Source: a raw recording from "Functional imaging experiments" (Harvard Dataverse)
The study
Two-photon imaging of one mushroom body output neuron type (MBON03, MBON04 or MBON22) in 27 tethered Drosophila, each in five 5-min trials labelled alone, before, during, after-1h and after-2h. File labels are inferred to mean single-housed, group-housed, or single-housed with no second fly introduced.

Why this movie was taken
It is one of many routine recordings, from a fly inferred to be single-housed and never given a second fly. It is epoch 2 of 5 (file label "before"), about 7 min after epoch 1 began; epoch 1 is the fly's control. The adult female is head-fixed on an air-supported ball; walking is not shown and there is no timed stimulus. MBON22 (MBON-calyx) neurites express both markers. Three panels show one field: top, green, GCaMP6s (calcium); middle, GCaMP6s dF/F, black (0 or less) to pale yellow (1.5 or more), F0 being each pixel's 20th percentile; bottom, magenta, tdTomato (calcium-insensitive). Single plane, 0.386 µm/pixel, orientation unknown; 300 frames, 1.00 s apart, each a mean of 8 raw frames, rigidly aligned and smoothed. Edges are reflection-filled. Focal drift, deformation and bleaching are uncorrected, so changes shared with tdTomato may not be calcium. The authors excluded the first minute because laser onset appeared to affect fluorescence.

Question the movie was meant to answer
Does calcium in MBON22 neurites change over 5 min in a solitary fly, and if so where and when, independently of tdTomato?

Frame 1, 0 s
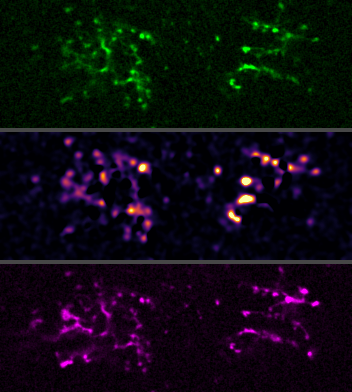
MBON22 is an atypical mushroom body output neuron. Its dendrites lie in the main calyx, the posterior pedunculus and the ventral lateral horn, and its terminals run to the crepine on both sides of the brain [PMC4273437]. Its probable larval counterparts receive calyx input mainly from Kenyon-cell dendrites, the inhibitory APL neuron and octopaminergic neurons, and little from projection neurons [PMC10225628]; the adult neuron may be similar. Synaptic drive should raise calcium and pumps then clear it over about a second, so at one frame per second GCaMP6s reports slow shifts in activity rather than spikes. With no second fly or timed stimulus, this recording probes spontaneous and state-related activity.

The plane cuts two groups of thin, beaded neurites separated by a sparse gap. They could be calyx dendrites or the paired terminals, from one MBON22 or both. dF/F starts high but unevenly: varicosities and short segments at the inner edge of one group exceed the scale's top, while the other group is mostly moderate. The outer sites of both groups are bright in tdTomato but weak in GCaMP6s, whereas the inner neurites are bright in both. The outer sites may hold less calcium, express the markers in another proportion, or belong to different neurons.

The high opening dF/F may be real early activity, but laser onset, bleaching or focal drift could equally raise it. Only tdTomato's time course can begin to separate these.

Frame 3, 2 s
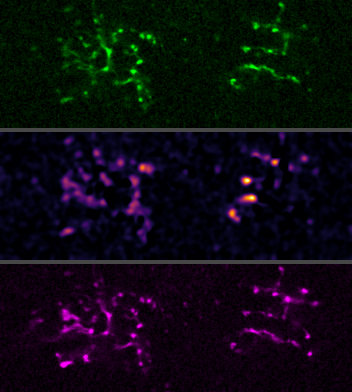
The brain probably shifts slightly through the imaging plane over these 2 s, so the early fall in GCaMP6s cannot be read as MBON22 calming down. dF/F drops along the inner edges of both neurite groups, mostly in the first second, and the hottest varicosities at the inner edge of one group shrink but stay elevated. The speed would suit calcium clearance and GCaMP6s unbinding after a burst of input.

tdTomato, however, falls just as much at these sites. The sparser group's inner varicosity loses nearly 40% of its GCaMP6s and about 45% of its tdTomato, and the lone varicosity between the groups fades to about a quarter in both. Calcium cannot do that to tdTomato; different stretches of the arbor coming into focus can. Body movement or settling of the preparation could be the cause.

The fall is not shared by every site. The denser group's outer lower varicosities gain dF/F over the same 2 s, though their tdTomato also rises a little. No calcium decline is needed to explain these frames.

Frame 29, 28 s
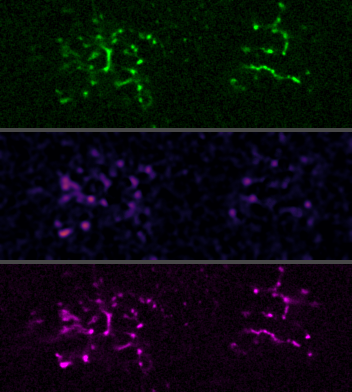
MBON22's outer neurites probably undergo a calcium rise and partial fall here, while the inner neurites mostly report movement. In the denser group's outer lower varicosities and the cluster above them, GCaMP6s relative to tdTomato climbs by about 70% from 2 to 19 s, then falls back by about a quarter by 28 s. The outermost varicosities of the sparser group rise and fall by the same amount at the same time. Neither bleaching nor simple focal drift would raise one marker against the other in both groups together, so shared synaptic drive is more likely, although laser onset could still contribute this early.

The sparser group's inner-edge varicosities behave differently. They stay strongly elevated until about 14 s, sag by 19 s, partly recover at 24 s and fall to weak dF/F at 28 s, and tdTomato follows each step. The ratio of the two markers stays nearly flat there, so the brain is probably still moving through the plane, perhaps as the fly shifts on the ball.

The opposite changes at 19 s are therefore not simply tilt: the outer sites change in calcium while the inner ones change in focus.

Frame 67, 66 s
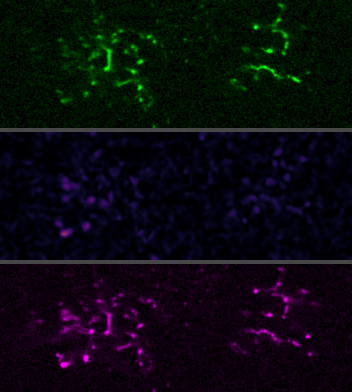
MBON22's outer neurites probably complete one calcium trough and one clear bout here, with both groups taking part. GCaMP6s relative to tdTomato sinks to its lowest of the interval by 46 s, climbs from about 50 s to more than twice that level at 62 s, then loses about 40% by 66 s. The denser group's outer lower varicosities and the sparser group's outermost varicosities make this excursion together, while tdTomato in the lower varicosities barely changes. Rising and then waning synaptic drive shared by these sites could produce it; behaviour is unseen.

The inner sites again follow the plane. Their recovery at 34 s is matched by tdTomato, and at 47 s the inner varicosity and curled neurite abruptly fade in both markers as the vertical segment sharpens in both, a one-second excursion. The weaker inner fall from 60 to 66 s, about 15 to 25%, is nearly the same in tdTomato, so it adds little evidence for a calcium drop across the whole arbor.

The collapse by 66 s therefore belongs mainly to the outer sites, where some signal still remains.

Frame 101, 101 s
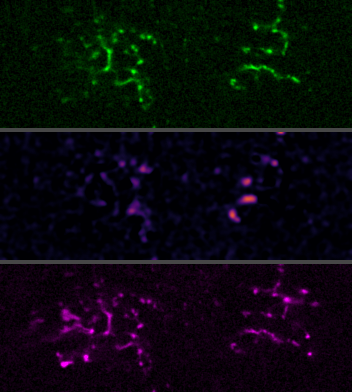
MBON22's outer neurites probably let calcium ebb over about 15 s and then rest at a low level. The denser group's outer lower varicosities brighten again briefly at 68 s, then dim steadily until about 84 s, when GCaMP6s relative to tdTomato is only about a third of its value at 68 s. It stays low to 101 s. The sparser group's outermost varicosities decline with them, while tdTomato in the lower varicosities remains bright. Such a slow fall outlasts GCaMP6s unbinding, so waning synaptic drive is likelier than clearance after one event. Low dF/F means near each site's own baseline, not silence.

The brief inner patches around 72 and 80 s, and the rebound at 101 s, are mainly movement. At 101 s dF/F jumps at the sparser group's inner varicosity, curled neurite and inner end of the lower neurite, which gain about as much tdTomato, while that group's vertical segment fades in both markers. The denser group's inner edge rises about 40% in GCaMP6s and nearly as much in tdTomato, so it gives no separate sign of calcium entry.

The outer lull is thus the main calcium event of this interval.

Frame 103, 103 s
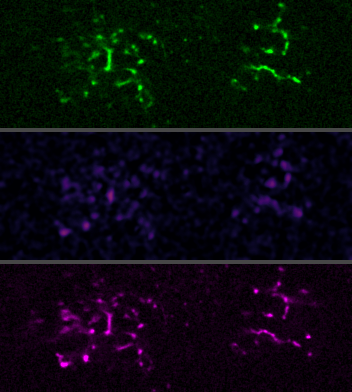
MBON22's outer neurites probably begin a new calcium bout here, partly hidden by another shift of the brain through the plane. GCaMP6s relative to tdTomato roughly doubles between 101 and 103 s in the denser group's outer lower varicosities and cluster, and it does the same in the sparser group's outermost varicosities. tdTomato in the lower varicosities changes by only a few per cent. A return of synaptic drive shared by these sites would fit, and bleaching cannot explain a recovery.

The collapse of the inner sites by 103 s is movement. The sparser group's inner varicosity, curled neurite and inner end of its lower neurite lose a third to a half of their signal in both markers, while the vertical segment sharpens in both. This reverses the change seen at 101 s, supporting a brief excursion of the plane rather than a local calcium burst.

The two changes coincide within about a second, so the fly's movement and this rise in activity may be linked, but behaviour is unseen. Weak dF/F spread over other sites is too small to assign.

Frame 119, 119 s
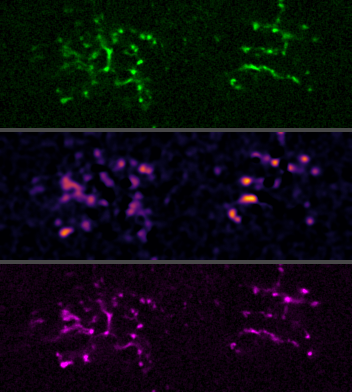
MBON22's outer neurites probably sustain the calcium rise that began at 102 s. GCaMP6s relative to tdTomato climbs through 106 s to a plateau near 110 s, more than three times its level at 101 s, dips at 114 s, recovers by 116 s and remains high at 119 s. The denser group's outer lower varicosities and cluster and the sparser group's outermost varicosities share this course, so common drive explains it better than input to one branch, and tilt is unlikely because the lower varicosities keep nearly constant tdTomato.

The surge at 119 s is another plane excursion. The sparser group's inner varicosity, curled neurite and inner end of the lower neurite roughly double or more in both GCaMP6s and tdTomato, as the vertical segment fades by nearly half in both, repeating the 101 s configuration. The denser group's inner edge also rises similarly in both markers. The outer sites, meanwhile, gain nothing relative to tdTomato.

The widespread brightening therefore does not show calcium entering both groups' inner neurites, and the outer bout continues through it.

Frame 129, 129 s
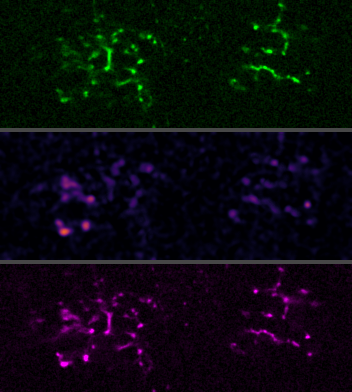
MBON22's outer neurites probably hold their calcium high throughout these 10 s, untroubled by a displaced plane. tdTomato keeps broadly the 119 s arrangement for about 8 s. By 129 s the sparser group's inner varicosity and curled neurite have faded in both markers while the vertical segment sharpens, and their high dF/F collapses. A held change in the fly's posture could do this, but behaviour is unseen.

Within the held position, dF/F dips in both groups at 121 s and recovers by 124 s. The sparser group's inner varicosity loses about a quarter and regains about half in both markers, so this is jitter in focus rather than shared calcium drive. At 129 s the denser group's inner edge loses roughly a quarter to a third in both, again leaving no separate calcium decline.

The outer sites behave otherwise. GCaMP6s relative to tdTomato stays near its plateau in the denser group's outer lower varicosities and in the sparser group's outermost varicosities, before, during and after the return. Their persistence makes a calcium rise shared by these outer sites the best explanation.

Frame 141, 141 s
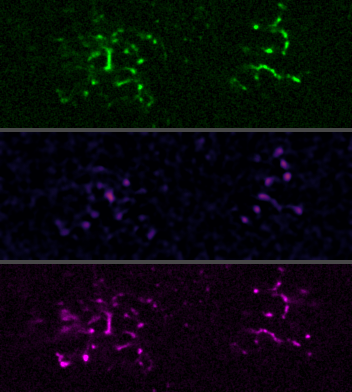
MBON22's outer calcium bout probably ends here, after about 35 s of elevation with brief dips. The denser group's outer lower varicosities and the cluster above them hold high dF/F through 135 s. From 136 s GCaMP6s relative to tdTomato falls by almost half within about 5 s, and it is still declining at 141 s. tdTomato stays bright in the lower varicosities, though the cluster blurs. The stepwise fall suits synaptic drive waning over several seconds.

The sparser group's outermost varicosities decline in the same proportion at the same time, so the change is shared by the outer sites of both groups rather than confined to one branch.

From 137 s, weaker dF/F rises on the denser group's inner stem and the sparser group's vertical segment and lower neurite. These sites brighten in tdTomato as well and the ratio of the two markers there stays flat, so a small plane shift explains them and nothing shows activity moving between branches.

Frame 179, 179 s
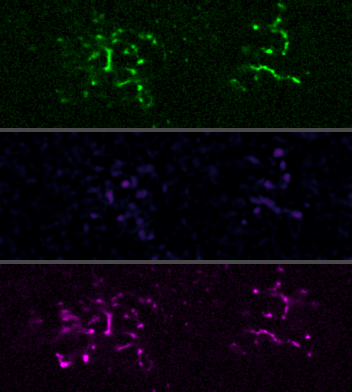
MBON22 shows two different episodes here, and only the second is a good calcium candidate. In the first, the inner pattern begun at 137 s builds to about 154 s on the denser group's inner stem, the sparser group's vertical segment and two of its lower inner varicosities, then subsides by 166 s. tdTomato rises and falls in step at these sites, so a slow shift of the plane explains it. Meanwhile the outer sites sink to a deep low, with GCaMP6s relative to tdTomato at its least about 160 s.

From 165 s, calcium probably rises again in the denser group's outer lower varicosities and cluster and in the sparser group's outermost varicosities. The ratio more than triples, peaks at 171 to 172 s, and is back to under half that peak by 179 s. tdTomato in the lower varicosities changes little, and its pattern across the inner neurites is almost the same at 171 and 179 s, so focus cannot explain the difference. The outer sites of both groups move together, so they probably share drive, or belong to a distinct set of neurites. Their return means the decline at 141 s was a pause rather than a lasting end.

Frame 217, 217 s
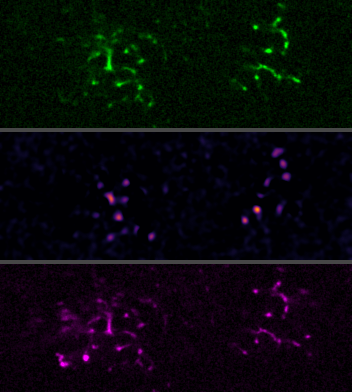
MBON22's outer neurites probably rest at low calcium through this interval, while the brain drifts slowly through the plane. In the denser group's outer lower varicosities, GCaMP6s relative to tdTomato keeps falling after 179 s, levels off by about 184 s and stays low to 217 s, when GCaMP6s is barely visible although tdTomato is still bright. The sparser group's outermost varicosities stay equally low. About half a minute at this floor suggests that shared drive is weak or absent, although GCaMP6s bleaching could contribute.

The growing inner dF/F is not evidence of rising calcium. From 185 s elevation gathers at the denser group's inner stem and a few nearby spots, and at the sparser group's vertical segment and two lower inner varicosities. It strengthens by 198 s and peaks at 217 s. These are the sites of the 154 s episode, and tdTomato follows them again: the lower varicosities brighten in both markers, while the inner end of the sparser group's lower neurite fades in both. Across these inner neurites the ratio of the markers changes by only about 1%. Recurrence at the same places suggests the brain is revisiting one position.

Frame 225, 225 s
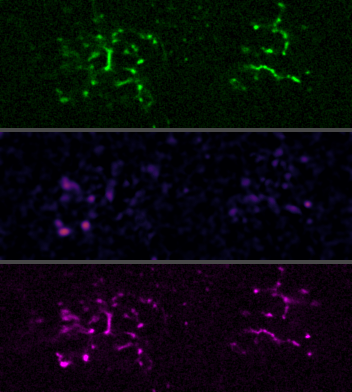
MBON22 probably begins another calcium rise in its outer neurites, while its brain jitters between two positions in the plane. GCaMP6s relative to tdTomato starts to climb at 221 s in the denser group's outer lower varicosities and the cluster above them, and by 225 s it has more than doubled from 220 s. tdTomato in the lower varicosities stays bright throughout. The GCaMP6s recovery means bleaching alone cannot explain its near absence at 217 s.

The inner-stem pattern instead collapses by 218 s, returns at 221 s and again at 224 s, then fades. tdTomato alternates with it, especially around the sparser group's vertical segment and lower inner varicosities, supporting movement. The outer rise survives this alternation: 220 and 225 s have similar tdTomato arrangements but different outer GCaMP6s.

The sparser group's outermost varicosities join the rise. The largest one recovers its tdTomato by 218 s, while its GCaMP6s stays low until about 221 s, so focus returned first and calcium followed. Shared drive to the outer sites of both groups is the best explanation.

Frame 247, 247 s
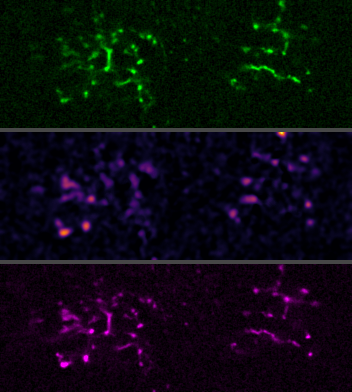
MBON22 probably raises calcium in its outer neurites in two bouts, and the second is sustained to the end of the interval. GCaMP6s relative to tdTomato in the denser group's outer lower varicosities and cluster peaks at 228 s, halves by about 239 s, then recovers by 70% between 240 and 243 s and stays high at 247 s. The sparser group's outermost varicosities follow the same course. The scattered inner pattern at 236 s comes with a changed tdTomato arrangement, so movement shapes that frame. Between 240 and 243 s, however, tdTomato in the lower varicosities hardly changes while their GCaMP6s jumps, making renewed synaptic drive the better explanation.

By 247 s, dF/F also rises along the denser group's inner edge and in the sparser group's inner varicosity, curled neurite and lower neurite's inner end. This is mostly movement. tdTomato at these sites rises by about 30 to 80% from 243 s, as much as GCaMP6s does, and the vertical segment fades in both markers, echoing the 119 s configuration. The inner neurites therefore give no firm sign of a calcium rise across the arbor.

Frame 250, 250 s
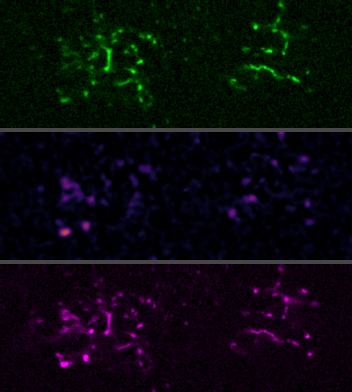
MBON22's outer calcium bout probably eases here without ending. GCaMP6s relative to tdTomato stays high in the outer sites of both groups to 249 s and is about a sixth lower at 250 s, though still elevated, while tdTomato in the lower varicosities holds nearly steady. A dip in shared synaptic drive could explain this, with clearance and GCaMP6s unbinding taking a second or two.

The inner neurites dim as well, but much of that fall is focal. From 248 to 250 s GCaMP6s drops by about 10 to 30% along the denser group's inner edge and at the sparser group's inner sites, and tdTomato drops by about 7 to 16% at the same places. The extra GCaMP6s loss leaves the ratio of the markers only about 7% lower, which may be a small calcium decline or signal blurred in from elsewhere. An order of inner sites first and outer sites later cannot be read from it.

The background also darkens by about a tenth, in tdTomato as well as GCaMP6s, so that part is not calcium.

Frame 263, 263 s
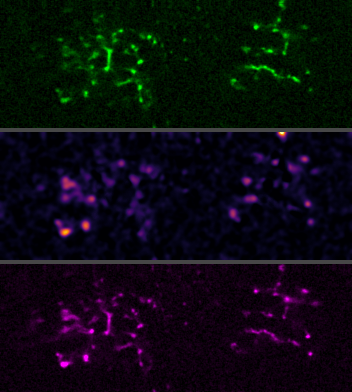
MBON22's outer neurites probably let calcium ebb to about 255 s and then raise it again in two steps. GCaMP6s relative to tdTomato in the denser group's outer lower varicosities and the cluster above them weakens but stays elevated, recovers by 257 s, dips at 259 s, then climbs by about 30% to its highest level of the interval at 263 s. The sparser group's outermost varicosities rise with them. tdTomato in the lower varicosities stays within several per cent, so fluctuating synaptic drive shared by these sites is the best explanation, and bleaching cannot produce the rise.

The brightening of the sparser group's inner varicosity and the inner end of its lower neurite, and of the denser group's inner edge, is a plane shift. Between 259 and 263 s these sites gain tdTomato as well as GCaMP6s, about doubling in both at the inner varicosity, while the vertical segment fades by about 30% in both. The ratio of the markers across the inner neurites barely changes. The hot spot at the sparser group's cut upper stem is unreliable because that edge is reflection-filled.

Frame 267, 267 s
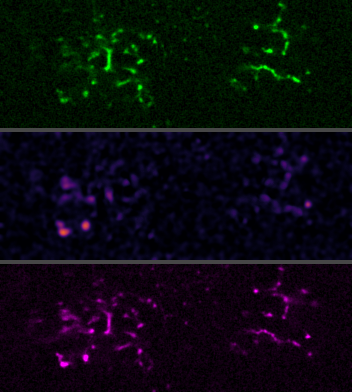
MBON22 probably keeps calcium elevated in its outer neurites while the brightening elsewhere ends. GCaMP6s relative to tdTomato stays on its plateau from 263 to 267 s in the denser group's outer lower varicosities and in the sparser group's outermost varicosities. The cluster above the lower varicosities dims in dF/F, but its tdTomato dims too, so it need not have lost calcium. Continuing synaptic drive shared by these sites would explain their persistence.

The inner fall is movement. dF/F stays high in both groups at 264 s, eases at 265 s and falls most by 266 s. By 267 s the sparser group's inner varicosity, curled neurite and inner end of its lower neurite are near baseline, as is much of the denser inner edge. The speed would suit calcium clearance and GCaMP6s unbinding, but these sites lose about a third to a half of their signal in both markers, while the vertical segment sharpens in both. Across the inner neurites the ratio of the markers changes by only about 2%.

The outer sites come through this shift unchanged, which supports calcium rather than focus as the cause of their elevation.

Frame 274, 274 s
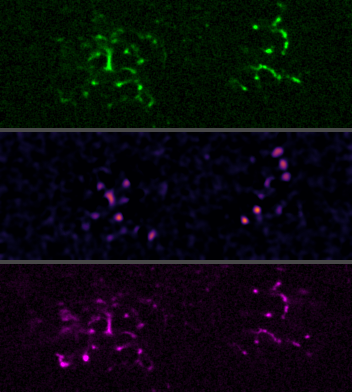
MBON22 probably ends the calcium bout in the denser group's outer branches here, about 30 s after it rose again near 243 s. The outer lower varicosities start to fade by 268 s, lose most of their dF/F by 271 s and are near baseline by 274 s, while their tdTomato stays bright. The cluster above them and the sparser group's outermost varicosity fade too, though tdTomato there softens somewhat. This slow decline suits Kenyon-cell input waning over several seconds, much like the one ending at 141 s.

The inner rise is probably mostly movement. Weak dF/F on the denser group's stem and the sparser group's vertical segment from 271 s jumps at 274 s, along with two lower inner varicosities that also sharpen in tdTomato, as at 154 and 217 s. Outer calcium had mostly fallen before that jump, so the shift cannot explain all of the decline. Still, low outer signal has repeatedly accompanied this position, so posture, brain state and focus may be linked.

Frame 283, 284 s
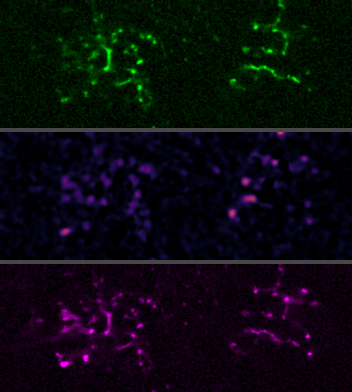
MBON22 keeps calcium low in the denser group's outer branches for about 7 s and probably raises it modestly by 284 s, while the brain shifts repeatedly through the plane. The inner pattern of stem, vertical segment and two lower inner varicosities weakens at 275 s, nearly vanishes at 279 s and is strong again by 281 s. tdTomato around the sparser group's vertical segment alters at 279 s and regains its 274 s arrangement by 281 s, so movement explains this better than bursts of Kenyon-cell drive.

By 284 s, the plane reaches something like the 119 s position: the sparser group's curled neurite and inner end of its lower neurite emerge in both markers as its vertical segment fades. One outer lower varicosity of the denser group regains GCaMP6s while its tdTomato, already bright, changes little, so some local calcium entry is plausible. The weaker rise in the cluster above is less secure because tdTomato sharpens there too. Outer signal again returns with a position change, keeping posture-linked activity and focus hard to separate.

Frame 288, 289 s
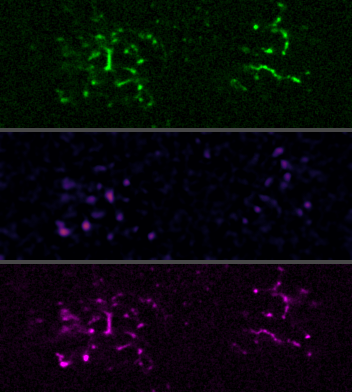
MBON22 probably sustains a local calcium rise in the denser group's outer lower varicosities, strengthening the tentative case at 284 s. The second varicosity joins the first by 285 s, and both stay clearly elevated through 288 s, weakening only modestly by 289 s, while their tdTomato remains bright and little changed. Continued input from a subset of Kenyon cells could explain this. The sparser group's upper outermost varicosity also keeps weak dF/F, so shared drive remains possible.

The inner sites of the sparser group are better explained by movement. Its inner varicosity, curled neurite and inner end of the lower neurite hold high dF/F to 285 s, drop at 286 s, partly return at 287 s and fade by 288 s. Their tdTomato weakens too, and the vertical segment sharpens in both markers by 289 s. The outer varicosities remain elevated even as the denser group's stem gains dF/F at 289 s, so low outer calcium is not tied strictly to that shift.

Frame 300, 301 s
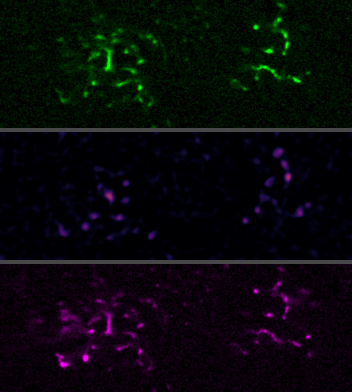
MBON22's outer neurites probably carry their calcium bout to one last peak and then let it fall. In the denser group's outer lower varicosities dF/F eases at 291 s, is brightest at 293 s along with the cluster above them, holds to 295 s, then drops by 297 s and stays weak but above baseline to 301 s. Their tdTomato stays bright throughout, so waning synaptic input followed by clearance is the better explanation. The sparser group's outermost varicosities rise and fall with them, again suggesting shared drive.

The denser group's stem and the sparser group's vertical segment gain dF/F to 301 s, but their tdTomato rises too. Relative to 289 s the stem gains 4% in GCaMP6s and 3% in tdTomato, so this is movement rather than calcium moving inward.

Over five minutes, this solitary fly's labelled neurites fall into two sets. The outer sites of both groups share recurring calcium bouts, with GCaMP6s changing about fourfold relative to tdTomato. The inner sites show almost none beyond a slow drift and fluctuations of less than a tenth. Whether the two sets are two neurons or parts of one is unknown, and the cause of the bouts is untested.

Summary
MBON22 gathers input in the calyx, pedunculus and lateral horn and sends terminals to the crepine on both sides [PMC4273437]; the plane here could hold either. Synaptic drive admits calcium, pumps clear it, and GCaMP6s reports the balance over seconds. The neurites form two sets. At the outer sites of both groups (the denser group's outer lower varicosities and cluster, the sparser group's outermost varicosities), GCaMP6s relative to tdTomato changes about fourfold, in recurring bouts: about 3 to 33 s, 49 to 69 s (peak 62 s), 102 to 139 s, 166 to 174 s, 221 to 235 s, 240 to 269 s and 283 to 297 s. Deep lows separate some of them, near 84 to 101, 150 to 164 and 180 to 220 s. At the inner neurites the ratio only drifts up by about a quarter over five minutes, with fluctuations of less than a tenth. Their large dF/F changes, as at 0, 101, 119 to 127, 154, 217, 247, 263, 274 and 284 s, are matched by tdTomato, because the brain moved repeatedly through the plane.

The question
The movie answers yes for the outer sites. Calcium probably changes there independently of tdTomato, and in both groups together: their ratios correlate at 0.97 with no lag at one-second resolution. At 171 and 179 s the inner tdTomato pattern is almost the same, yet the outer ratio differs about 2.5-fold. For the inner neurites the answer is little or none: position accounts for almost all of their GCaMP6s change. The first bout falls in the minute the authors excluded, so it is less secure. Two other recordings of this fly show the same two sets and repeated outer bouts. One fly and one plane cannot show the cause or any effect of solitude.

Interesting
First, the outer bouts are shared across both groups and last from under 10 s to over 30 s. Shared input, or one neuron reaching both groups, could explain this, and separate input to single branches is not needed. Confidence in the bouts is high, in their source low. Imaging Kenyon-cell or other input alongside MBON22 would test it.

Second, the two sets also differ four- to fivefold in their average proportion of GCaMP6s to tdTomato, with few sites in between. They may be two neurons, such as the left and right MBON22 or another labelled cell, or parts of one neuron with different resting calcium. Confidence that they are distinct is high, in any identity low. Single-cell labelling and reconstruction would decide.

Third, the outer bouts are linked to brain position: the inner tdTomato pattern predicts nearly half of their variation, although similar positions can have very different outer calcium. Walking changes activity across the fly brain [PMC10168698], so posture or behavioural state may move the brain and drive these neurites together, but walking is not shown. Confidence is low. Recording behaviour with volumetric imaging and a calcium-insensitive green control would separate these.

